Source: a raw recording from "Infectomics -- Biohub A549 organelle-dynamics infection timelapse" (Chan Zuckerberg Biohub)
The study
Live A549 human lung adenocarcinoma cells carrying a fluorescent reporter are filmed over time on Mantis, a combined label-free and light-sheet microscope. With this marker the archive has uninfected control fields (wells B1, B3) and fields infected with Zika virus at MOI 5 (wells B2, C2).

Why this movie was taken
It is one uninfected control field, well B3, with no virus or vehicle added; nobody chose it for what it shows. Top panel: green is G3BP1, a cytosolic protein that gathers in stress granules; magenta is the mCherry infection sensor. From general knowledge, such sensors are anchored in the endoplasmic reticulum and move into the nucleus once the viral protease cuts them. Bottom panel: label-free phase of the same field, one plane. 100 frames, 10 min apart, from 15 to 31.5 h after the other wells were infected; 0.189 µm per pixel. Fluorescence is a projection that may not span the whole cell depth, shown with gamma 0.7 and fixed contrast; the brightest parts can saturate. Bleaching, drift and focus are not corrected. Fields of one well can overlap.

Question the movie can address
Without virus, where are G3BP1 and the sensor in the cells, and does either their distribution or the cells' appearance change over time?

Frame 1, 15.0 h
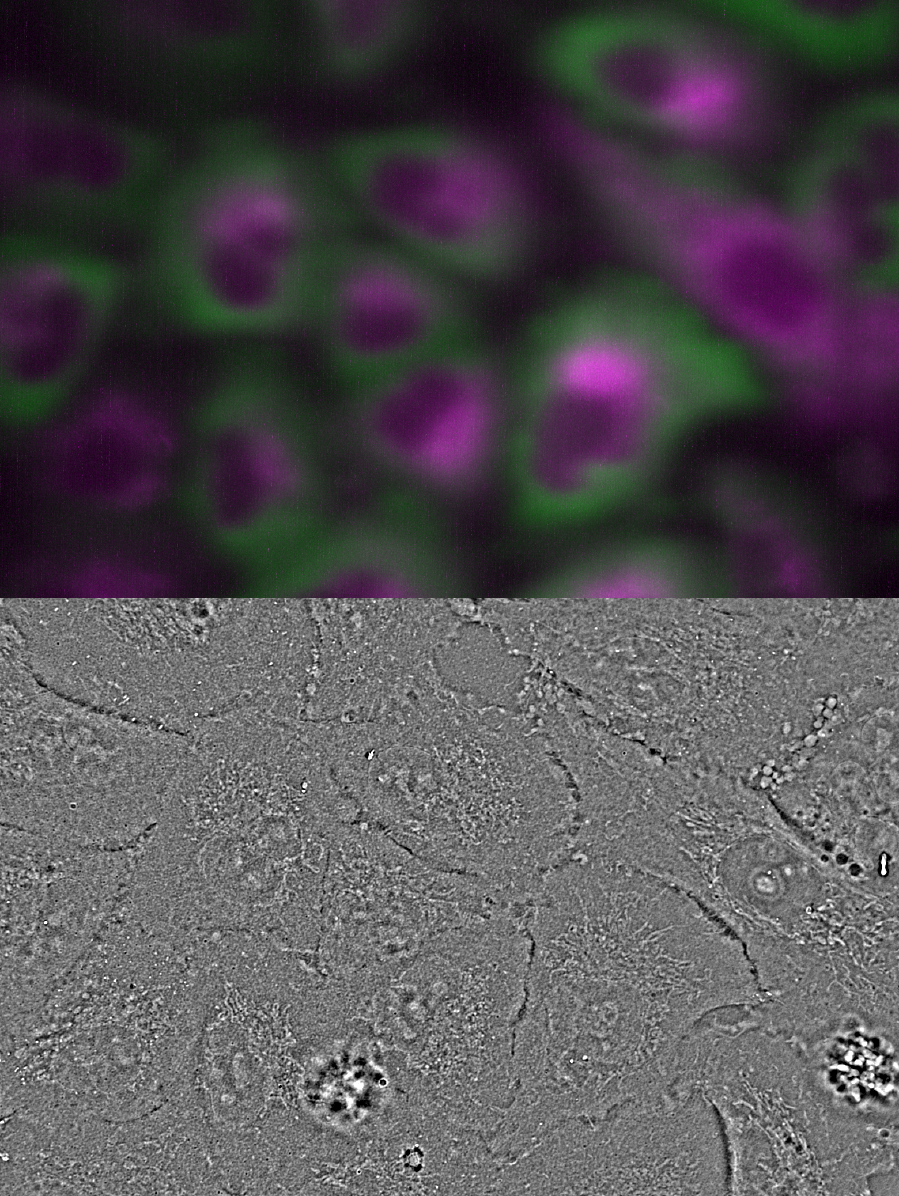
These A549 lung epithelial cells form a nearly closed sheet and carry two reporters that could reveal infection or stress. G3BP1 is an RNA-binding protein that normally stays dispersed in the cytosol. In other work, when translation initiation stalls, it binds the released mRNAs and condenses with them into stress granules. The mCherry sensor is expected to sit on the endoplasmic reticulum, where Zika virus assembles its replication machinery, until the viral protease frees it to enter the nucleus. With no virus here, the field tests whether either reporter moves on its own.

At 15 h the cells look unstressed. G3BP1 fills the cytoplasm smoothly, leaves the nuclei dark and forms no visible granules, though the blur could hide small ones. The sensor is concentrated beside the nucleus, often as a cap on one side, probably where ER is densest. Its weaker signal over nuclei may be ER above or below them, or a little uncleaved or free sensor inside. Expression varies: one elongated cell has ample sensor but little G3BP1. In phase, cells lie flat with nucleoli and threadlike, probably mitochondrial, networks around their nuclei. Two compact, dark-grained clumps are probably remains of dead cells, so some background death may already have occurred.

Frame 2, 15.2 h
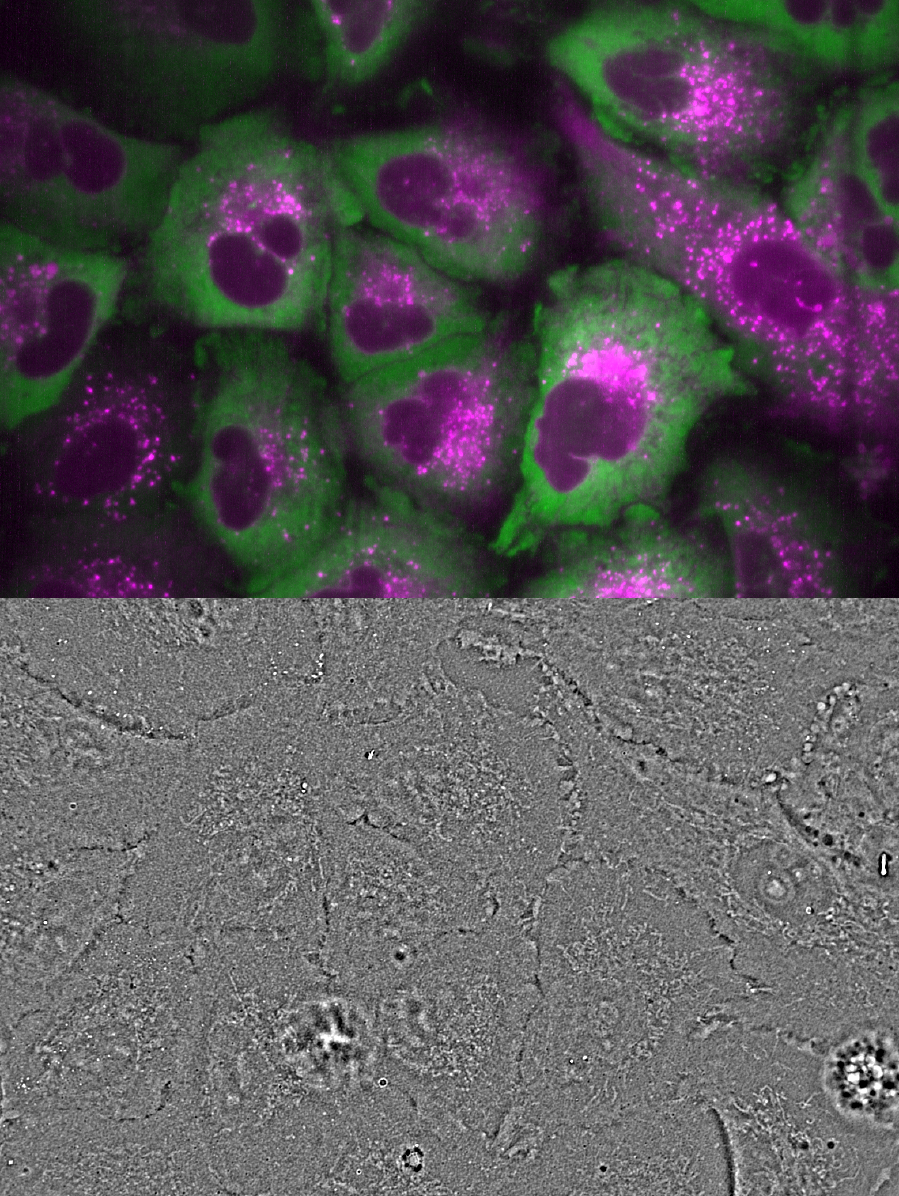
The cells probably did not reorganise in these ten minutes: the fluorescence came into focus, and everything sharpened at once. G3BP1 is still spread through the cytoplasm, out to the thin ruffled margins and excluded from nuclei. No stress granules are visible even now, which strengthens the reading that translation is not broadly stalled.

The sensor needs a correction: the caps I attributed to dense ER are mostly clusters of discrete puncta beside the nucleus, and in the elongated cell they scatter widely. Their size and perinuclear clustering suggest lysosomes or late endosomes, where mCherry often survives after the rest of a fusion protein is degraded, though sensor aggregates or Golgi-associated vesicles are possible. A weaker haze around them, and faint lines along some nuclear folds, may be the ER-anchored pool. Nuclei hold only dim, even signal, so uninfected cells have a low nuclear baseline. Many nuclei are lobed or indented, often facing the puncta, probably where the centrosome and its organelles crowd them.

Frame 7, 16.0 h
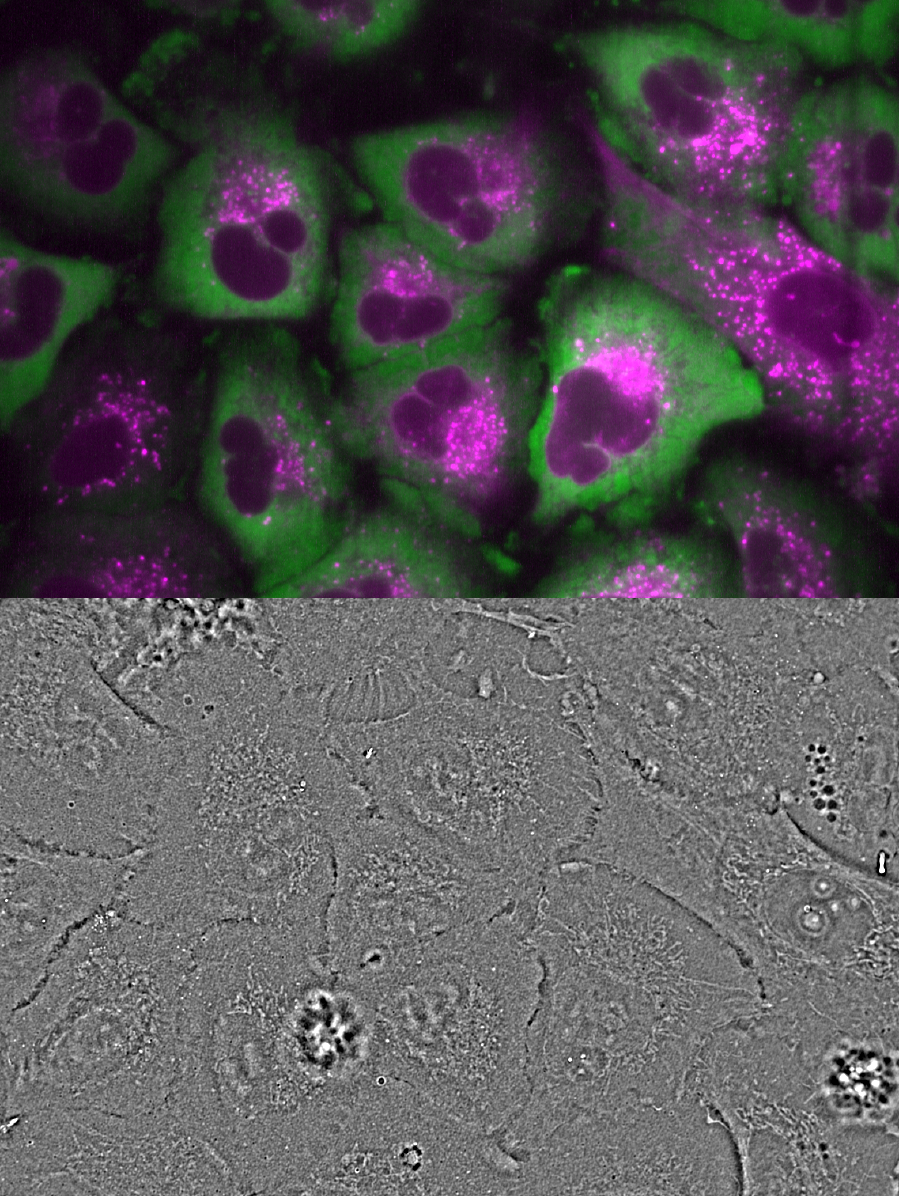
A cell at the sheet's border probably dies while the rest crawl on. It is flat, with diffuse G3BP1 and a smooth, dark nucleus, at 15.7 h. Within ten minutes it collapses inward under a coat of coarse blebs, its G3BP1 splits into lumps and a sensor-bright line crosses its nucleus, which still partly excludes G3BP1. By 16.0 h a dark-grained clump and scattered G3BP1 fragments are left. Blebbing with an apparently closed envelope favours apoptosis over mitotic rounding, although no death marker is present and much of the cell lies outside the field.

The cell richest in G3BP1 gradually withdraws its ragged, pointed tail, and its opposite, serrated margin smooths into a broad lamella ending in a blunt corner, probably through actin-driven protrusion and myosin-driven retraction. The elongated cell carries its nucleus and surrounding puncta along its long axis, so the sheet is more mobile than "nearly closed" implied.

In the surviving cells G3BP1 remains diffuse, with no granules. Its fine radial gaps probably mark mitochondria excluding cytosol, since phase shows threads radiating in that cell. The sensor puncta travel with each nucleus, and no nucleus fills with sensor.

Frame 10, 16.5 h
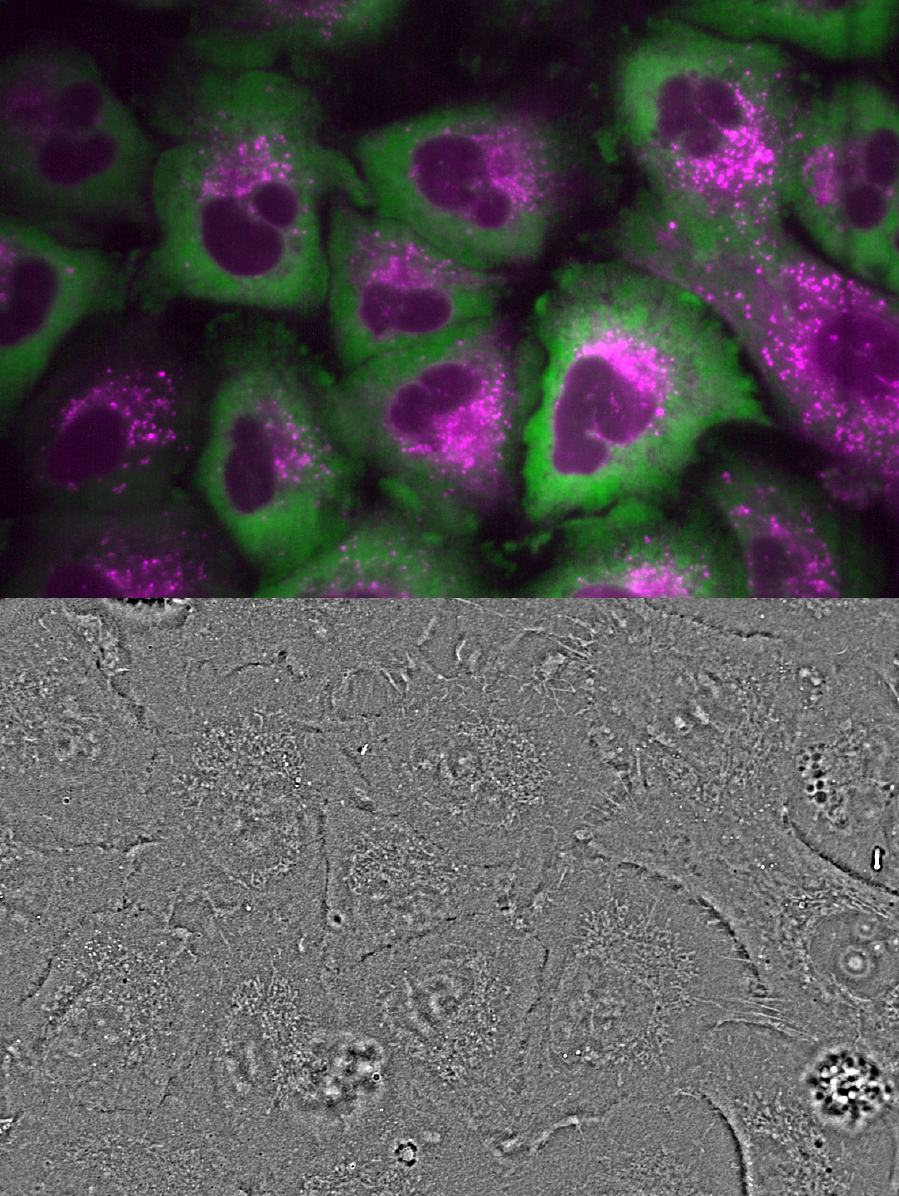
The elongated cell is drawing in its long tail while its nucleus moves the opposite way, which indicates directed crawling, probably with myosin contracting the rear as adhesions let go. Its tip blunts and ruffles by 16.3 h, and its nucleus ends nearer the field edge. Patchy G3BP1 now appears where that tail lay, perhaps because the neighbour above is spreading into or over the space.

Neighbours also close the gap left by the cell that blebbed: broad G3BP1-filled margins advance into it from 16.2 h, while its dark-grained remains shrink out of view at the border.

The G3BP1-rich cell spreads its upper margin into a thin, radially streaked lamella, while its blunt corner becomes toothed. Fine lines trail from that corner in phase, resembling retraction fibres, so the corner was a temporary shape.

None of this remodelling brings stress granules or sensor-filled nuclei.

The clump over the central cells loosens and shifts without visible G3BP1 or sensor of its own, favouring debris lying on the sheet. The older clump beside the elongated cell overlaps a dim, lumpy sensor haze, so it may be a reporter cell's remains, though autofluorescence is possible.

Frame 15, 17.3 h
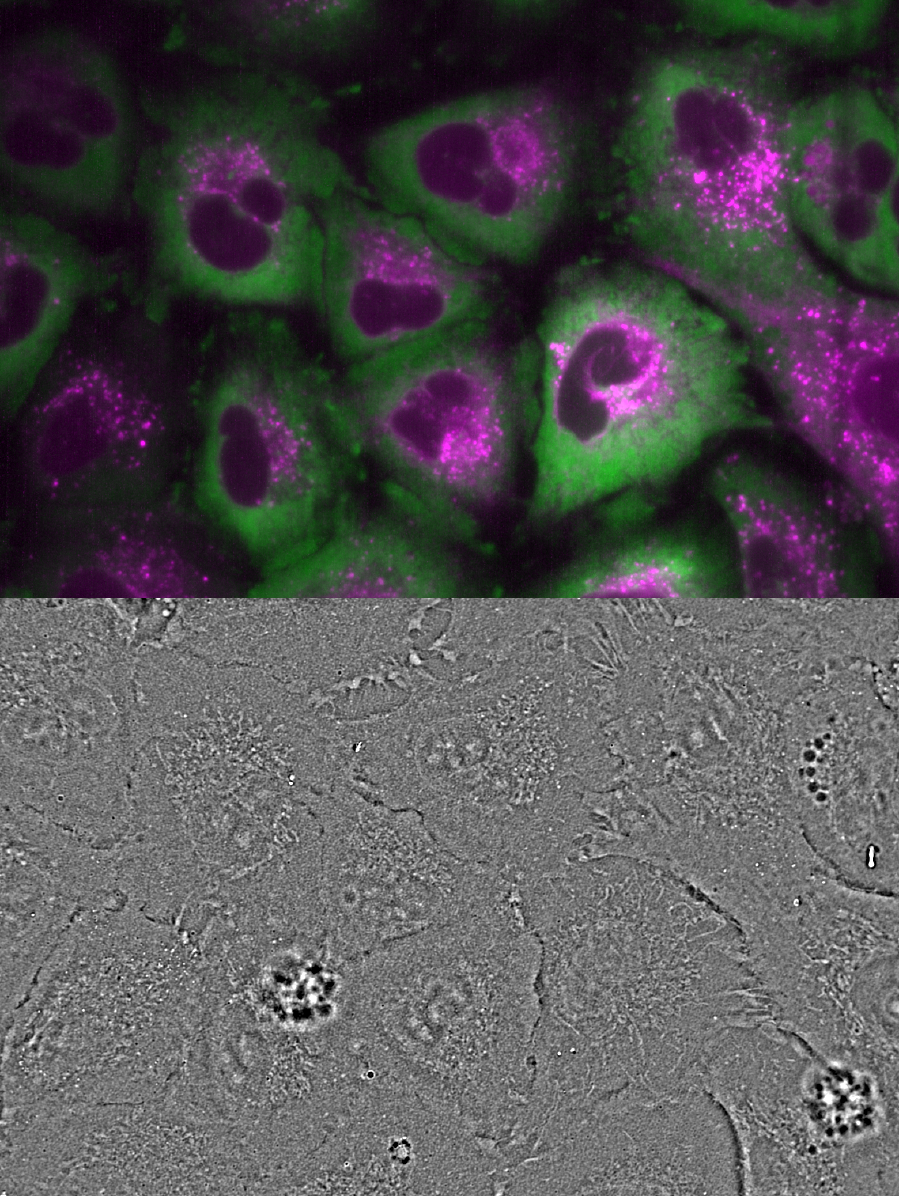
The G3BP1-rich cell is still remodelling: it sharpens the corner at its base by 16.8 h and draws its opposite, toothed corner inward after 17.0 h, so protrusion and retraction remain local. Its lobed nucleus becomes a deep crescent clasping a sensor-bright band only in the last ten minutes. ER or vesicles may be packed into a deepening fold, but its thin margins blur at the same time, so a higher focal plane may merely expose an existing cleft.

The elongated cell's nucleus continues toward the field edge. A thin streak of sensor haze now runs along its border with the G3BP1-rich cell, so its tail may be less fully withdrawn than I suggested.

G3BP1 stays diffuse and no nucleus fills with sensor, so this motility and nuclear reshaping alone trigger neither reporter.

The central clump is compact again and jumps roughly 22 µm between 17.2 and 17.3 h, supporting loosely attached debris; its earlier loosening was not lasting disintegration.

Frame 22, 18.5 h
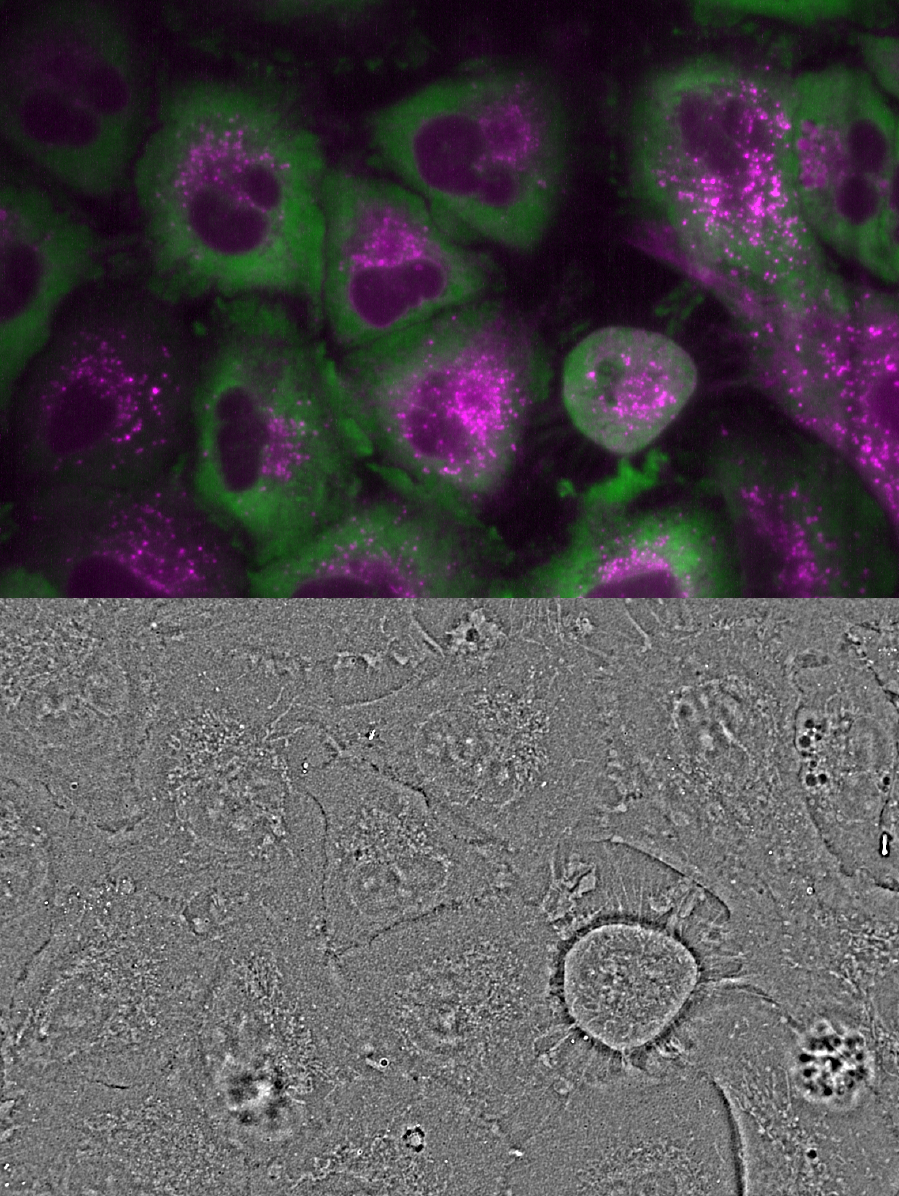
The G3BP1-rich cell has probably entered mitosis. It keeps its spread, angular shape and dark nucleus through 18.3 h, then rounds within ten minutes into a smooth body about 24 µm wide. In phase, radial fibres resembling retraction fibres link it to its former footprint, as expected when adhesions disassemble and cortical tension rises. Loose G3BP1-positive patches below it may be leftover membrane or a neighbour's ruffles.

The sharply excluded nucleus is gone: G3BP1 now spans almost the whole body except a small dark patch, with sensor puncta and haze mixed in. Nuclear envelope breakdown would explain this, though projecting a taller cell could hide an intact nucleus. Early death or detachment remains possible, but no blebs or fragmentation are visible, unlike the cell that collapsed at 15.8 h; division would settle it. Such mixing could mimic nuclear sensor entry without virus, a useful caution from this control. No granules are evident here or in the neighbours, which stay spread.

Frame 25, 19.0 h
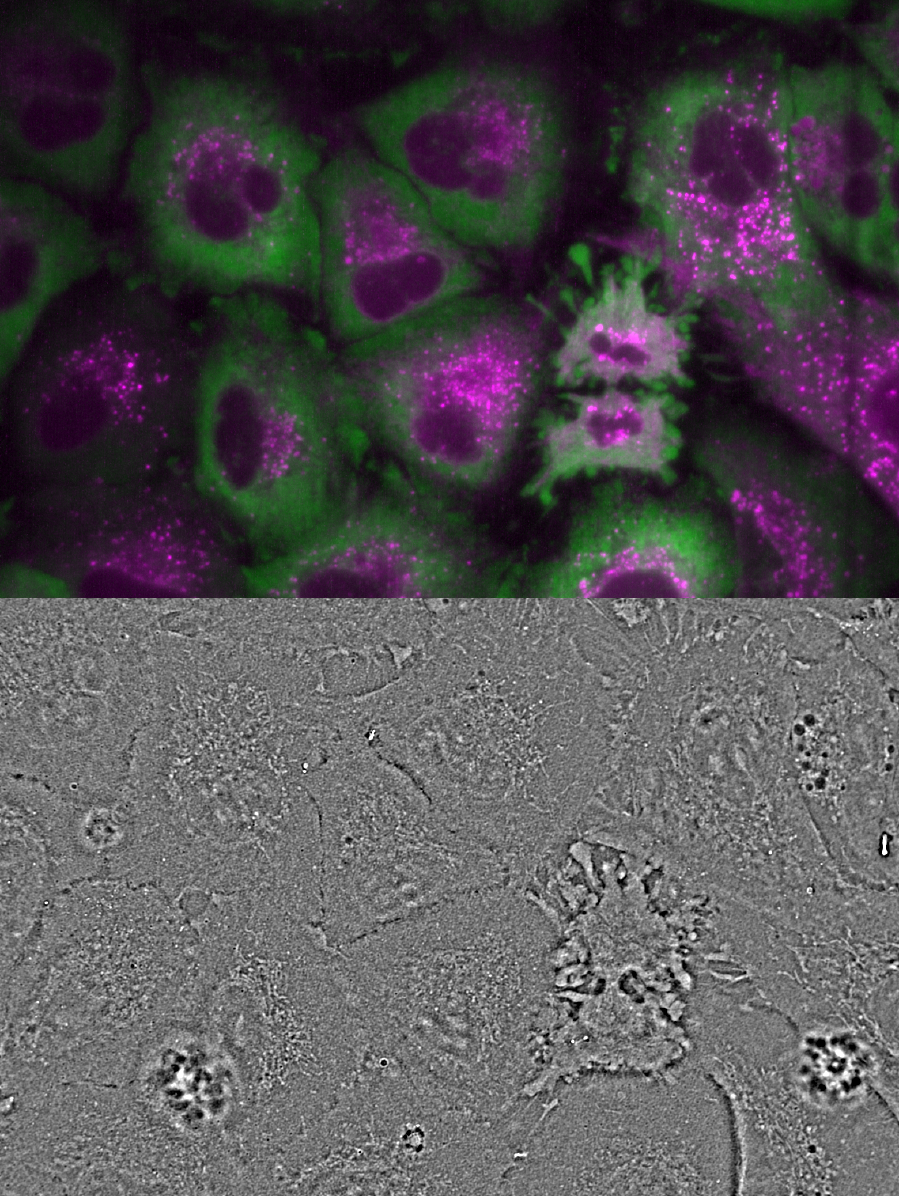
The G3BP1-rich cell has divided, confirming mitosis. It contracts further to about 18 µm across by 18.8 h, as rising cortical tension would produce, while retraction fibres keep it tethered. G3BP1 enters its centre, but the sensor puncta and haze form a surrounding ring. This fits an open nucleus and a spindle region that keeps out ER and vesicles, so I overstated the sensor mixing.

Within the next ten minutes, chromosome separation, furrowing and respreading produce two similar daughters. Small, lobed zones in each already exclude G3BP1, probably reassembling nuclei, although compact chromatin could also exclude it. Sensor puncta crowd around them, so organelles were shared between the daughters. Blebs and fingers fringe both cells as they respread over the old footprint, probably using its fibres. Abscission cannot be judged.

The G3BP1 patch below joins the lower neighbour by 18.7–18.8 h, favouring that cell's ruffle. No stress granules are visible in the daughters or neighbours, so division alone triggered none here.

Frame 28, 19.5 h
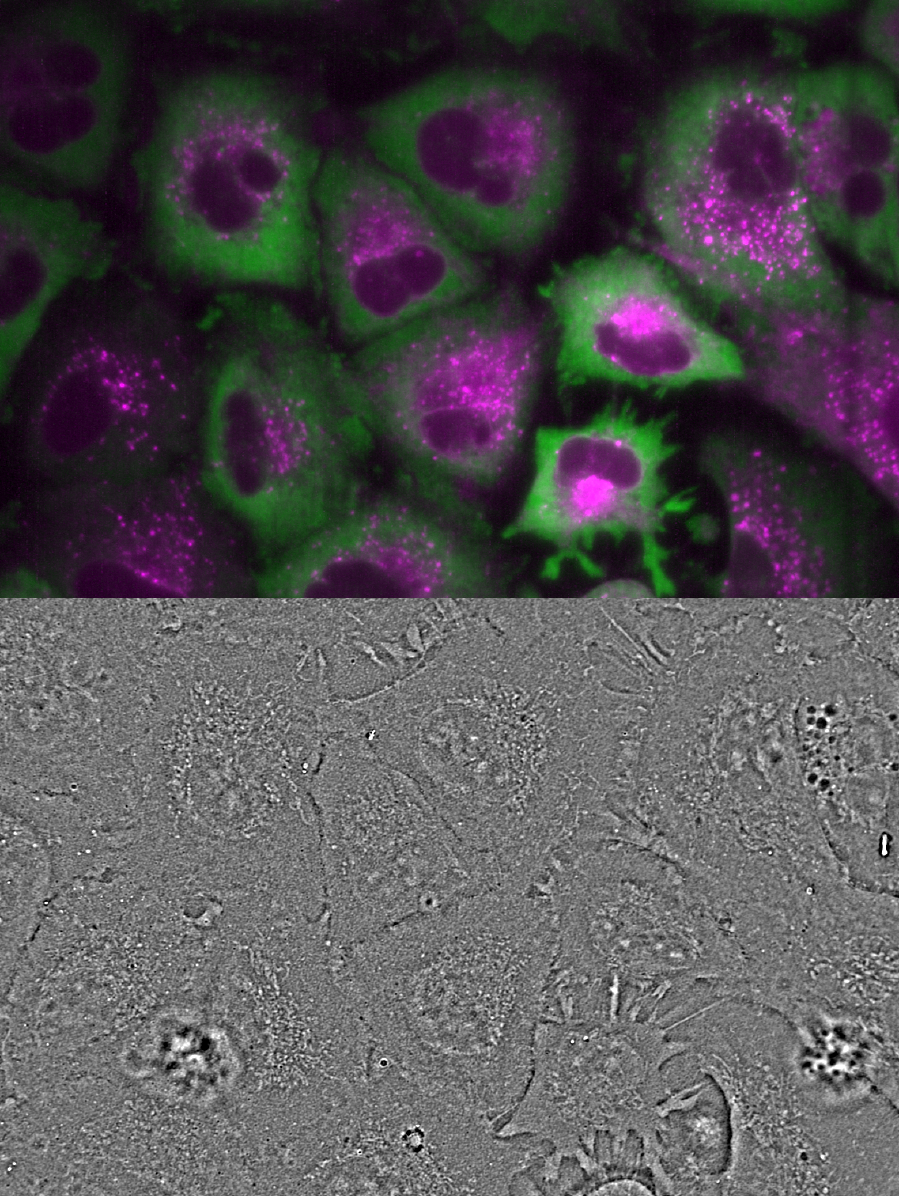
The two daughters are leaving mitosis and rebuilding interphase order. Each nucleus regains sharp G3BP1 exclusion and widens from about 11–12 to 16–18 µm, consistent with a resealed envelope importing protein as chromatin decondenses. The sensor haze withdraws from the margins, and the puncta gather on the side of each nucleus away from the sister, forming a tight cluster by 19.5 h. That is where the spindle poles would have been, so dynein probably pulls vesicles and nearby membranes toward each centrosome. The nuclei hold only dim sensor, with no infection-like filling.

The daughters pull apart as the gap widens. A bright phase rod between them may be an intercellular bridge or a retraction fibre, so abscission remains unsettled.

The lower neighbour retracts into a smooth dome by 19.3 h, trailing fibres, and its sensor and G3BP1 overlap more. It is probably entering mitosis too, though much lies outside the field. The lower daughter extends fingers into the vacated space. No granules appear.

